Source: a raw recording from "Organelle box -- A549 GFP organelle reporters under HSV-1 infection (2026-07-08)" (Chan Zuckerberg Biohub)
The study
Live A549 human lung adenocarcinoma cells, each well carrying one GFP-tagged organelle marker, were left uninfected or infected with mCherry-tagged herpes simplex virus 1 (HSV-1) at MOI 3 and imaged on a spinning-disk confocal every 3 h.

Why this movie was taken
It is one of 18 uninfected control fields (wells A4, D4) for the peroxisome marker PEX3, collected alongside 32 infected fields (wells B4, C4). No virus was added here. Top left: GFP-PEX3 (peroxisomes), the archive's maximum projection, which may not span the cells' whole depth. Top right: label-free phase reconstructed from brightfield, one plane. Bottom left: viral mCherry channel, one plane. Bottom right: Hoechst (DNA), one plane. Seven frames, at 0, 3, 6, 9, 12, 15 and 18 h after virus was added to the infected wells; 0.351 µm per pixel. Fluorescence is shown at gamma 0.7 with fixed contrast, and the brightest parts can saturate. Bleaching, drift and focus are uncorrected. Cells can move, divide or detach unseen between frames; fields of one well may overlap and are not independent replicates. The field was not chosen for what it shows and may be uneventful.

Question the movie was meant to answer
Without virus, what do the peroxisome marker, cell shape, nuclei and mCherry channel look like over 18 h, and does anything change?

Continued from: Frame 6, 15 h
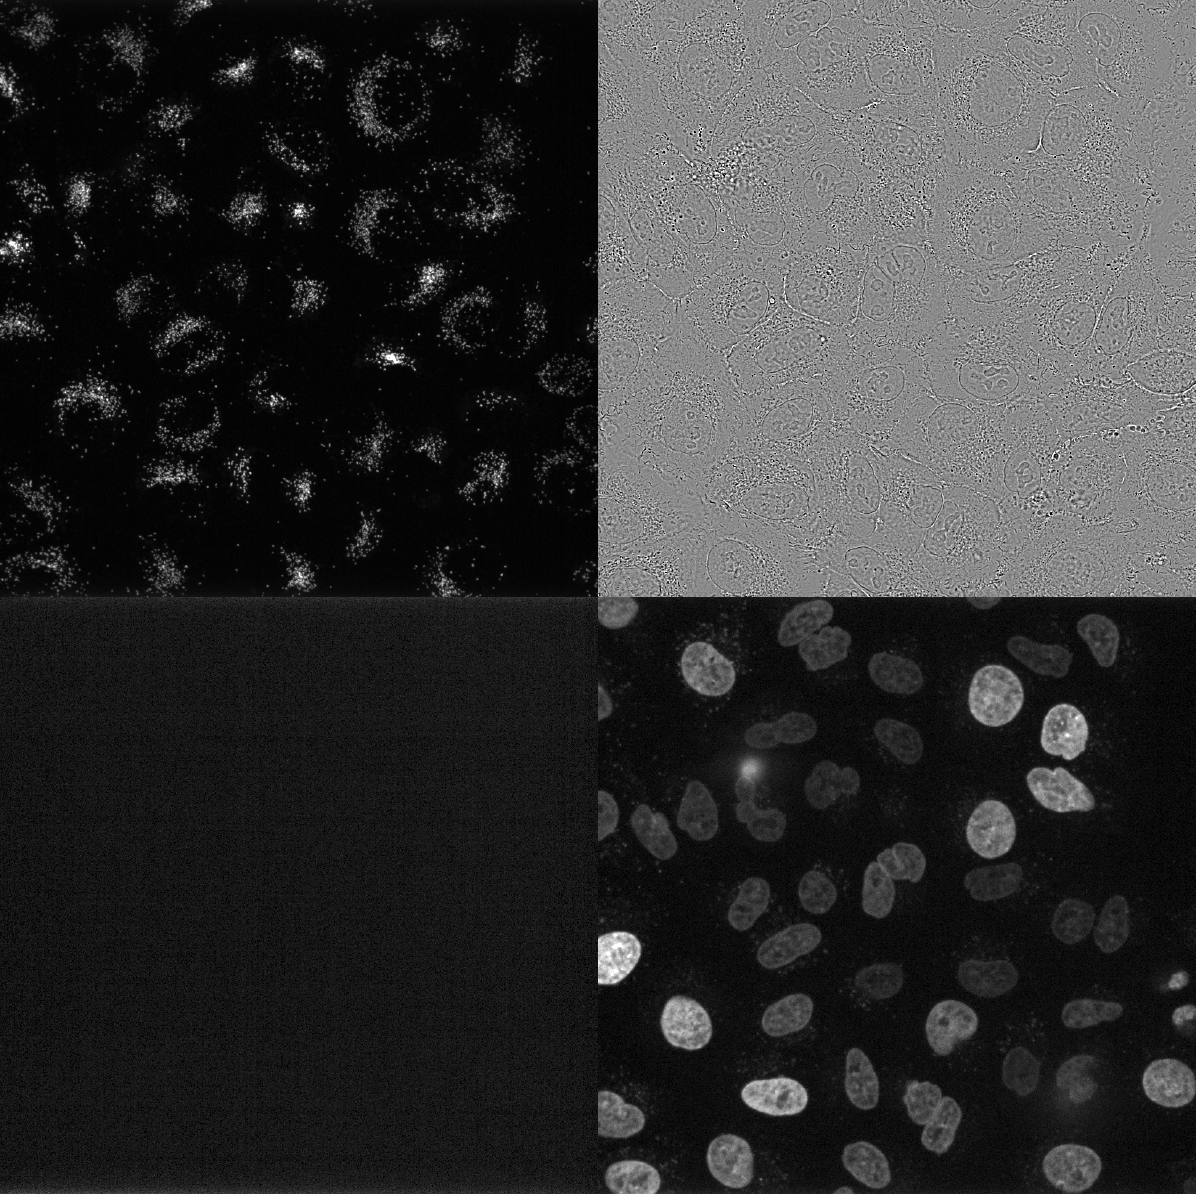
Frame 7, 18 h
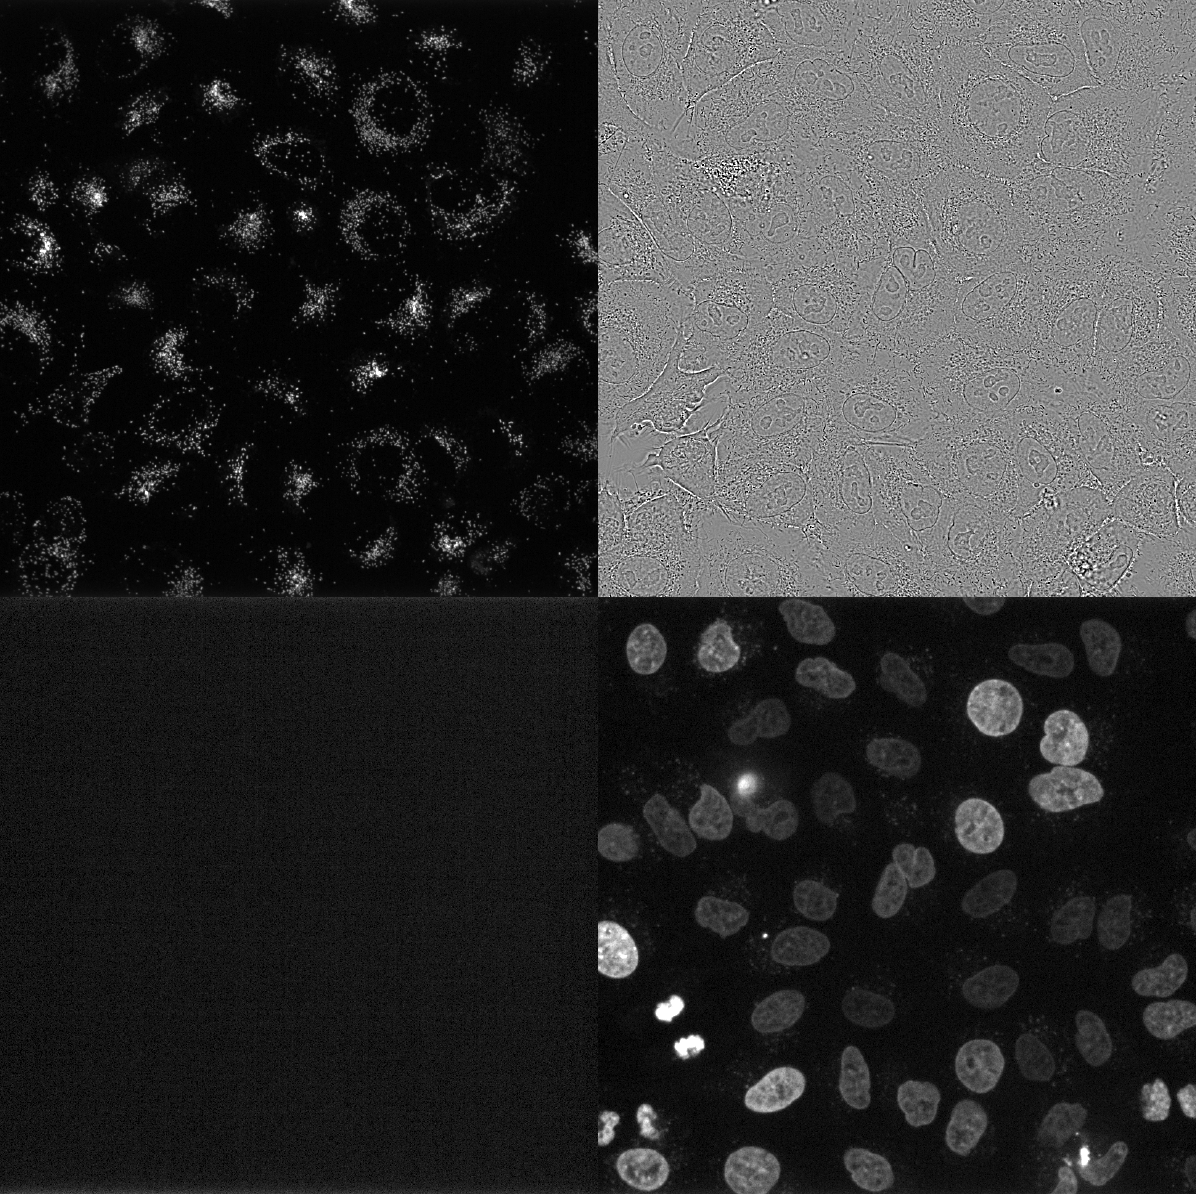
The uninfected cells are still dividing at 18 h. Low at left, a cell that was interphase at 15 h has separated its chromosomes into two similar, intensely compact masses, the clearest late anaphase or telophase so far. Its margins have pulled back, reopening a gap, and PEX3 puncta lie near both masses, though unevenly in this projection. At the lower-left edge and lower right, single nuclei have become small, textured pairs, probably recent divisions. The rounded right-edge sisters have respread with larger, decondensed nuclei, completing mitotic exit within 3 h.

Near the lower right, condensed DNA lies within a vacuolated body beside a crescent-shaped nucleus. It may be the earlier remnant back in focus, possibly engulfed, but a new death is also possible. At left-centre the long-standing hazy DNA mass is now brighter and compact over granular cytoplasm, probably a second dying cell condensing or coming nearer focus.

Elsewhere peroxisomes remain discrete in caps or rings. The field now holds about twice the PEX3 puncta resolved at 0 h, but roughly 65 to 75 per nucleus at both ends, so new organelles probably formed as cells divided, without a clear per-cell surge or loss. mCherry stays at background. Division, migration and occasional death therefore reshape this sheet without virus.

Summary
These A549 cells grow, crawl and divide without virus, and their peroxisome number rises with them. At 0 h the sheet is subconfluent, with discrete PEX3 puncta mostly capping one side of interphase nuclei, probably through microtubule transport toward the centrosome. Cells mainly move by 3 h; one apparently crosses about 50 µm in each of the first three intervals. At 6 h one cell holds a metaphase plate with scattered peroxisomes, another has made two compact daughters, a left-centre nucleus has become a pair, and a central cell is rounded and blebbing. By 9 h these sites hold re-formed nuclear pairs, though the central pair looks binucleate. A prometaphase cell at 12 h has two daughters by 15 h, and another cell is in late anaphase or telophase at 18 h. Visible nuclei rise from nearly 30 to about 50, though migration may contribute. Growth and spreading close most gaps by 15 h, and rounding reopens one at 18 h. One cell, apparently dying from the start, leaves condensed DNA, last followed with confidence at 12 h; a second DNA mass at left-centre, hazy early and compact by 18 h, is probably another death.

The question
The movie answers clearly for this field and only partly for controls in general. Peroxisomes stay as separate puncta throughout. Resolved puncta roughly double, from about 1,900 to 3,800, but stay near 60 to 80 per nucleus, as in one other field of this well and one of well D4. Inheritance alone would not keep that ratio, so new peroxisomes probably form. Total PEX3 signal rises only about a sixth, and bleaching, projection and crowded puncta leave modest per-cell changes unresolved. There is no evident general shift to diffuse PEX3. Cells crowd and flatten, round for mitosis (6, 12, 18 h), then respread. Nuclei divide, and many become dimmer. mCherry remains at background in every frame; in an infected field read the same way it rises from 9 h, and puncta fall by about a third by 18 h. Infected wells should be compared at matched times and densities, since division, lobed nuclei and occasional death occur without virus.

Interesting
1. Hoechst diverges between cells. Several bright nuclei at upper right and one at the left edge show no division, while many daughters are dim. In several divisions the two daughters together hold about the parent's signal, which favours dye or DNA shared out at division; slow cycling, polyploidy, bleaching and the single focal plane may add to it. Confidence is moderate. Test with lineage tracking, FUCCI and DNA-content cytometry, including an unstained control for Hoechst or light effects.

2. The blebbing cell with unequal DNA masses at 6 h apparently yields two lobed nuclei sharing one PEX3 group, beside a PEX3 cluster with no detectable DNA from 9 to 18 h. Failed nuclear partitioning, leaving a binucleate cell and an anucleate fragment, is possible; an out-of-plane nucleus is the main alternative, and confidence is low to moderate. Test with H2B, lamin and membrane imaging every few minutes in three dimensions.

3. Peroxisome layout varies: the large undivided upper-right cell opens its cap into a near-complete ring by 18 h, while some other cells keep tight clusters. The difference is visible; its link to cell spreading or centrosome position is a guess. Test with tubulin and centrosome labels, nocodazole and three-dimensional counts.

